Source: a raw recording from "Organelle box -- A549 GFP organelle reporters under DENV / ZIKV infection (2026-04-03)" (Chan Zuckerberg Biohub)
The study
Live A549 human lung adenocarcinoma cells, each well carrying one GFP-tagged organelle marker, were imaged in 3D every 6 hours on a spinning-disk confocal under four conditions: two uninfected replicate wells, Dengue virus and Zika virus. The collection lets organelle reporters be followed over time with and without infection.

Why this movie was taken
It is one of 18 uninfected control fields filmed with this marker (wells A1 and B1); this one is from well B1. No virus was added. Left panel: GFP-tagged LAMP1, a lysosome marker, as a maximum projection that may not span the whole cell depth, shown reduced in size with gamma 0.7; the brightest parts can saturate. Right panel: label-free phase of the same field, one plane. Scale 0.352 µm per pixel. There are only 4 frames, at 0, 6, 12 and 18 h after the first frame, so cells can move, divide or detach unseen between frames. No correction for bleaching, drift or focus was added. Contrast is fixed across the movies with this marker. Nobody chose this recording for what it shows, so it may be uneventful.

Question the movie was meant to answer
In uninfected cells, do the distribution and brightness of the LAMP1 signal, and the shape, number and position of the cells, change over 18 h, and if so how?

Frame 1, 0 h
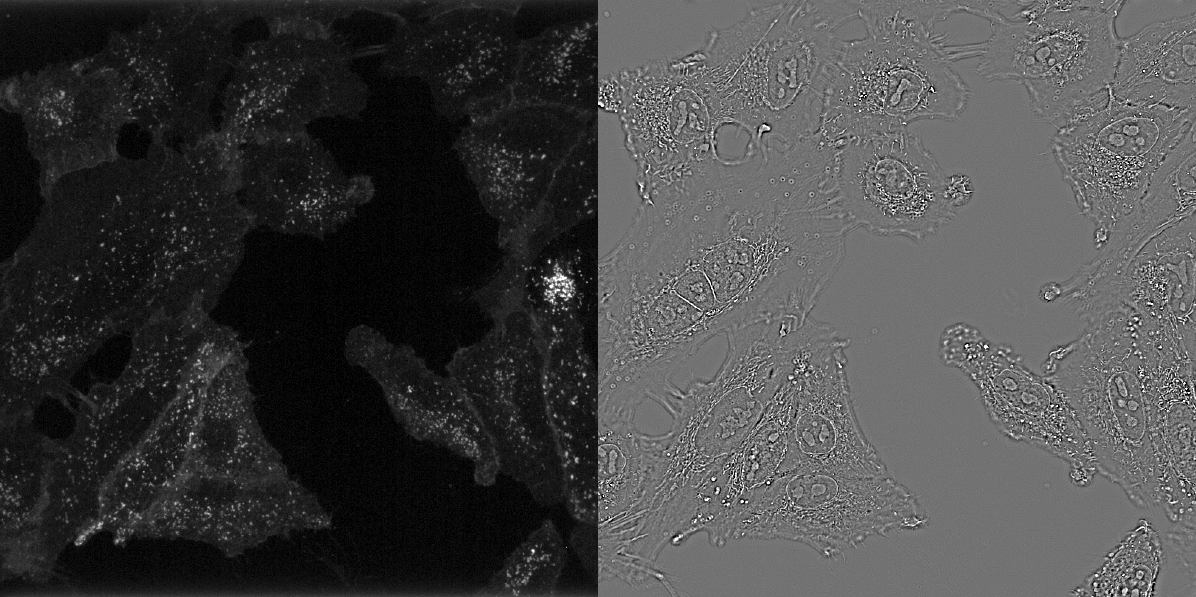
These are A549 lung adenocarcinoma cells whose lysosomes carry GFP-tagged LAMP1, a heavily glycosylated protein of the lysosomal membrane. From other work, LAMP1 is made in the ER, passes through the Golgi and reaches late endosomes and lysosomes directly or, for much of it, by way of the plasma membrane [PMC13193097]. Dynein draws these organelles toward the nucleus and kinesins carry them outward [PMC8938451], so their spread reflects transport, nutrient state and degradative load. With no virus added, this field tests how much the pattern shifts through ordinary growth and movement.

The cells are mostly flat, adherent interphase cells with distinct nuclei and nucleoli, forming loose sheets around open substrate. Most hold many discrete LAMP1 puncta, scattered or denser near the nucleus. Fainter signal along cell edges and contacts suggests some LAMP1 at the surface, perhaps because the tagged protein is overexpressed. The elongated cell bordering the gap is polarised: most of its puncta lie beside the nucleus and toward the end away from its blunt lobe, which holds few, though one frame cannot show its direction of travel. One cell at the right packs far brighter lysosomes into a tight cluster with little surface haze, probably from different expression or lysosomal load. A very broad cell on the left appears to contain several crowded nuclei with flattened, abutting faces and no LAMP1 seam between them, possibly after failed cytokinesis or fusion.

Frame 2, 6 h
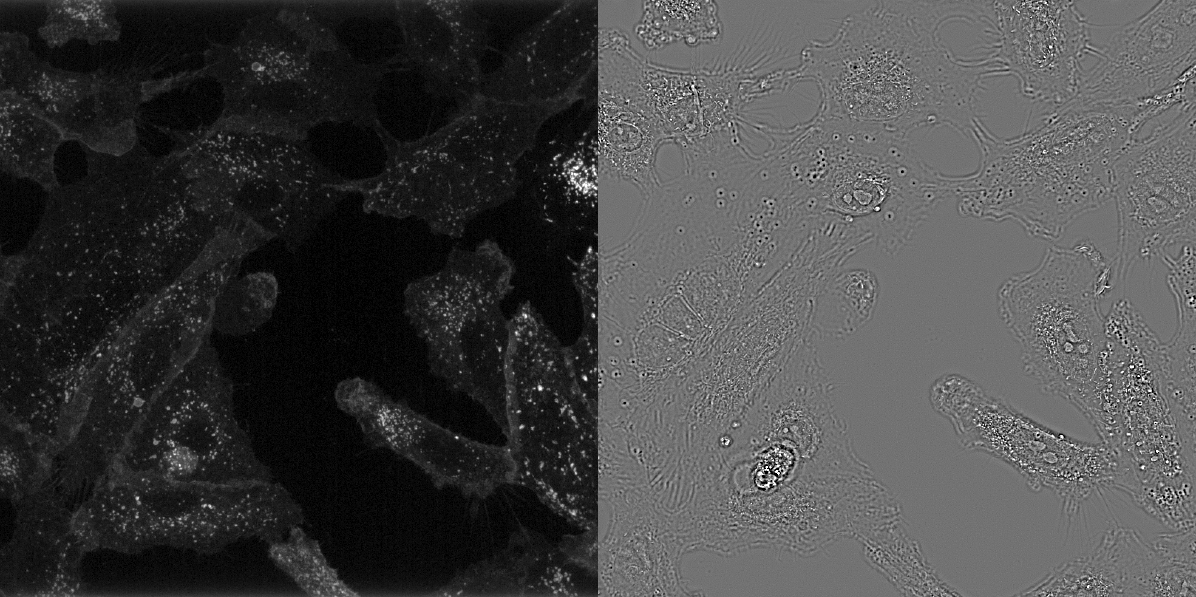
The uninfected cells rearrange substantially while keeping punctate lysosomes, so motility and contact remodelling account for most of the change, with no field-wide LAMP1 shift. Cells from opposite sides now meet across the top of the gap through a thin process, while on the right the sheet has opened. The bright-lysosome cell, if the same one, moved roughly 40 µm and kept its tight cluster, which makes its high signal look like a lasting trait.

The elongated cell has moved its lysosomes to the other side of its nucleus: puncta that lay mostly toward the end away from the blunt lobe now concentrate between the nucleus and that still puncta-poor lobe. Dynein probably gathers them around a centrosome on that side, and the nucleus has also moved away from the lobe, which may account for part of the switch. Fine fibres splay from the opposite end, as a retracting rear would leave, but the lobe itself shifted largely sideways, so the direction of travel remains unresolved.

In the lower-left sheet, a dense, refractile body, close to the size of a shrunken whole cell, has appeared beside a nucleus and coincides with a bright LAMP1 patch. A narrow, granular cell lay here at 0 h and could be its source. It could be a dying cell on top or engulfed material in a lysosomal compartment; one phase plane cannot tell.

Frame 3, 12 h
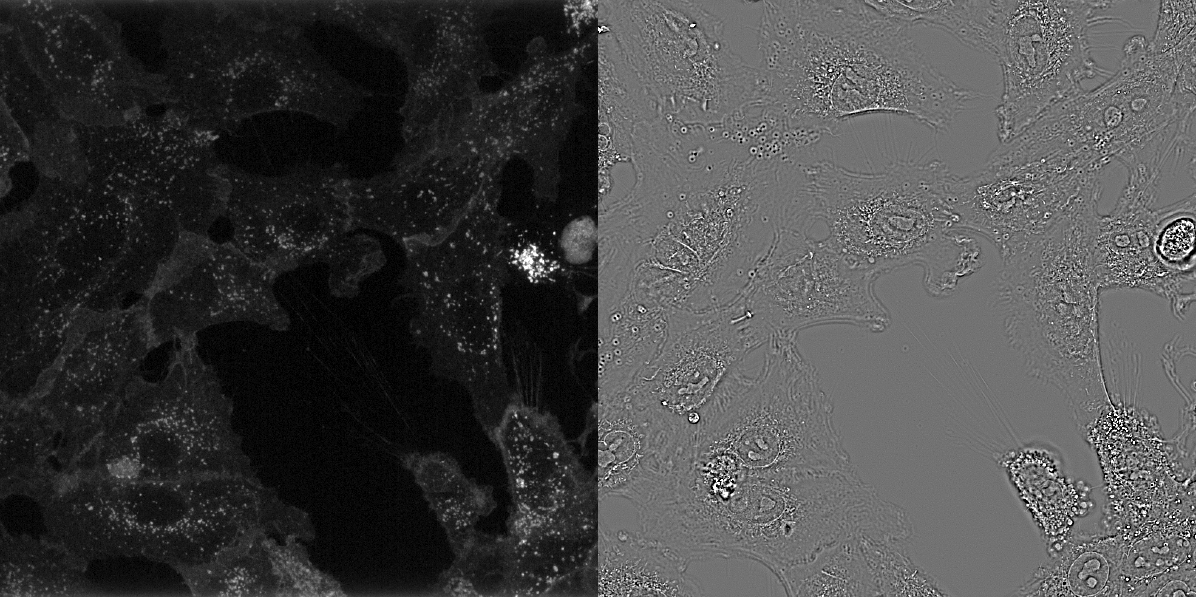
The uninfected cells keep rebuilding the sheet, again by movement and contact rather than any field-wide change in LAMP1. The opening on the right has partly closed: a well-spread cell now meets its upper neighbour along a LAMP1-positive seam.

The compact, phase-dense, blebby cell in the gap is probably the elongated cell after strong actomyosin contraction, though early death is possible. Fine LAMP1-bearing strands stretch from it across bare substrate, probably retraction fibres from an earlier extension. Similar fibres fan from the granular cell beside it. Their signal supports some LAMP1 at the plasma membrane.

The bright-lysosome cell, if the same, moved another 35 µm or so with its cluster intact. A second bright cluster has entered at the upper edge of the field, so more than one such cell is nearby and identity is less certain. Beside the first, a new round, refractile body has diffuse LAMP1 signal without resolved puncta; it may be mitotic or dying.

The dense body in the lower-left sheet remains beside a nucleus after the body shifted about 19 µm and the nucleus about 15 µm the same way. This fits engulfed material, though an adherent corpse could also be carried along.

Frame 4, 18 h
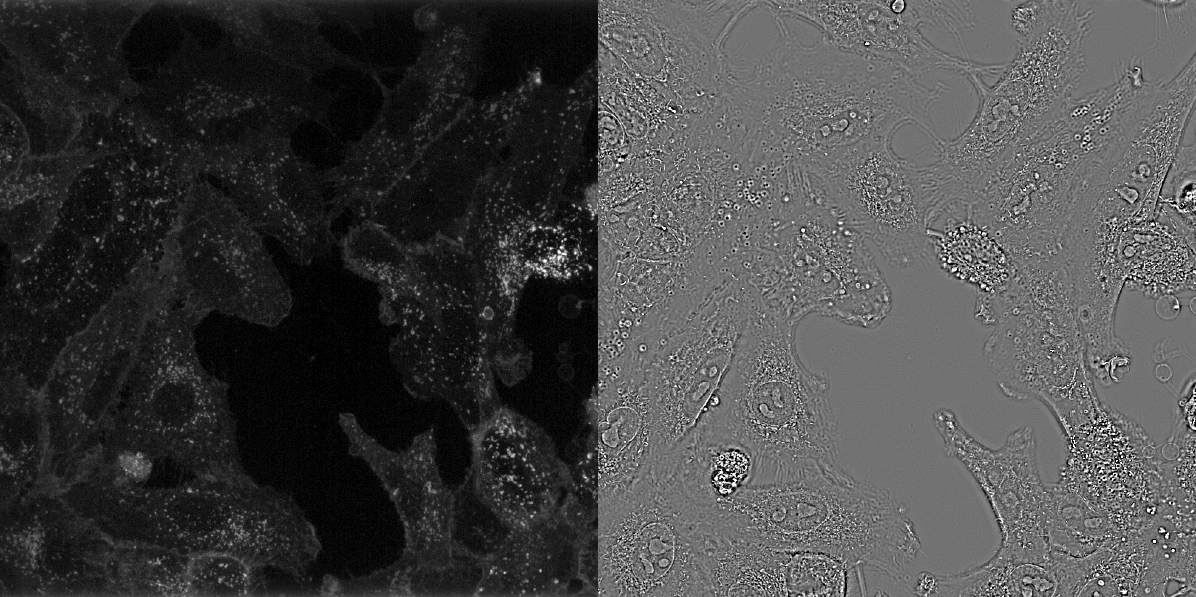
The uninfected cells continue remodelling the sheet, spreading into the upper opening, without a uniform change in LAMP1 brightness. The compact cell in the large gap has probably respread: a flat cell with two protrusions and scattered lysosomes lies there, favouring reversible contraction over death. However, a different compact, granular cell now sits across the gap, so identities could have been exchanged unseen.

The bright-lysosome cell, if the same, stayed nearly in place but loosened its tight cluster into puncta around its nucleus. Outward kinesin transport or simple cell spreading could explain this, so its brightness persists but its tight clustering does not. The adjoining cell also has dense puncta; whether they are related is unclear. A round, refractile body with equally strong LAMP1 signal is still close by, now cut off by the field edge. If it is the one seen at 12 h, it has neither respread nor become two daughters, which favours a dying or dead cell over ordinary mitosis. Thin LAMP1-edged vesicles nearby may be shed blebs.

In the lower left, the dense body moved only about 4 µm while the nearest nucleus shifted roughly 19 µm away and a slit of bare substrate opened between the neighbouring cells beside it. This weakens my engulfment reading; a corpse lodged between cells fits as well.

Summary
A549 cells deliver LAMP1 to late endosomes and lysosomes, which dynein draws inward and kinesins carry outward, so their arrangement follows cell shape and polarity as well as degradative load. Here, motile cells kept punctate lysosomes while repeatedly rebuilding their contacts. At 0 h, loose sheets bordered a large gap and most cells held scattered or perinuclear puncta. By 6 h, cells had met across the top of the gap, and the elongated cell had switched its lysosomes from the far side of its nucleus to the side facing its blunt lobe. At 12 h, neighbours had sealed part of the right-hand opening, and a compact, blebby cell, probably that elongated one, trailed thin LAMP1-bearing fibres. At 18 h, a spread cell with two protrusions lay there, suggesting reversible contraction if it is the same cell. The brightest cell kept a tight lysosome cluster through 12 h, then appeared to disperse it. Cells covered more of the substrate at each step, with bare area falling from about 27% to 15% of the field, but the gap stayed open.

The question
The movie answers partly. Most uninfected cells keep discrete puncta, and LAMP1 brightness shows no uniform change: its median over cell-covered area varied by only about 6%, and detected puncta went from about 42 to 39 per 1000 µm². Puncta density fell more in another field of this well (50 to 26) and in one of the other uninfected well (50 to 38), so small declines are not specific, and bleaching and focus were not corrected. Distribution changes within individual cells: the elongated cell moves its lysosomes across its nucleus between 0 and 6 h, and the brightest cell's cluster loosens between 12 and 18 h, roughly doubling its radius. Shape and position change strongly at every interval through spreading, contraction and contact remodelling; the brightest cell, if the same, moved about 40 and then 35 µm. Cells enter and leave the field. A round, refractile body seen at 12 h probably persists at the field edge at 18 h, which suggests death more than mitosis, but neither division nor death is established and a net change in number cannot be judged. Six-hour gaps leave identities uncertain.

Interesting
First, one cell carries far brighter lysosomes, tightly clustered from 0 to 12 h and looser at 18 h. A second such cell enters at 12 h, and similar cells, also with little surface haze, keep their clusters for 18 h in the other uninfected well, so this is probably a recurring cell type in the culture. High reporter expression or lysosomal stress could explain the brightness, though overexpression alone should also raise surface signal; a shift toward kinesin transport or cell spreading could explain the dispersal. I am fairly confident of the pattern, less of identity. Imaging every few minutes with LysoTracker, then staining endogenous LAMP1 and TFEB, would help.

Second, a dense, LAMP1-positive body appears in the lower-left sheet by 6 h, where a narrow granular cell had lain, and persists to 18 h. It may be an engulfed corpse or one lodged between cells; by 18 h the nearest nucleus had moved away without it. Its persistence is clear, its location is not. 3D imaging with a membrane dye and a pH-sensitive corpse label would decide.

Third, LAMP1 marks cell edges, seams and, most clearly at 12 h, fine fibres across bare substrate. Surface LAMP1 is likely, since newly made LAMP1 reporter in HeLa cells travels largely through the plasma membrane [PMC13193097]; overexpression or lysosome exocytosis could add to it. Staining unpermeabilised cells for LAMP1's luminal domain, with endogenously tagged cells as a comparison, would test this.

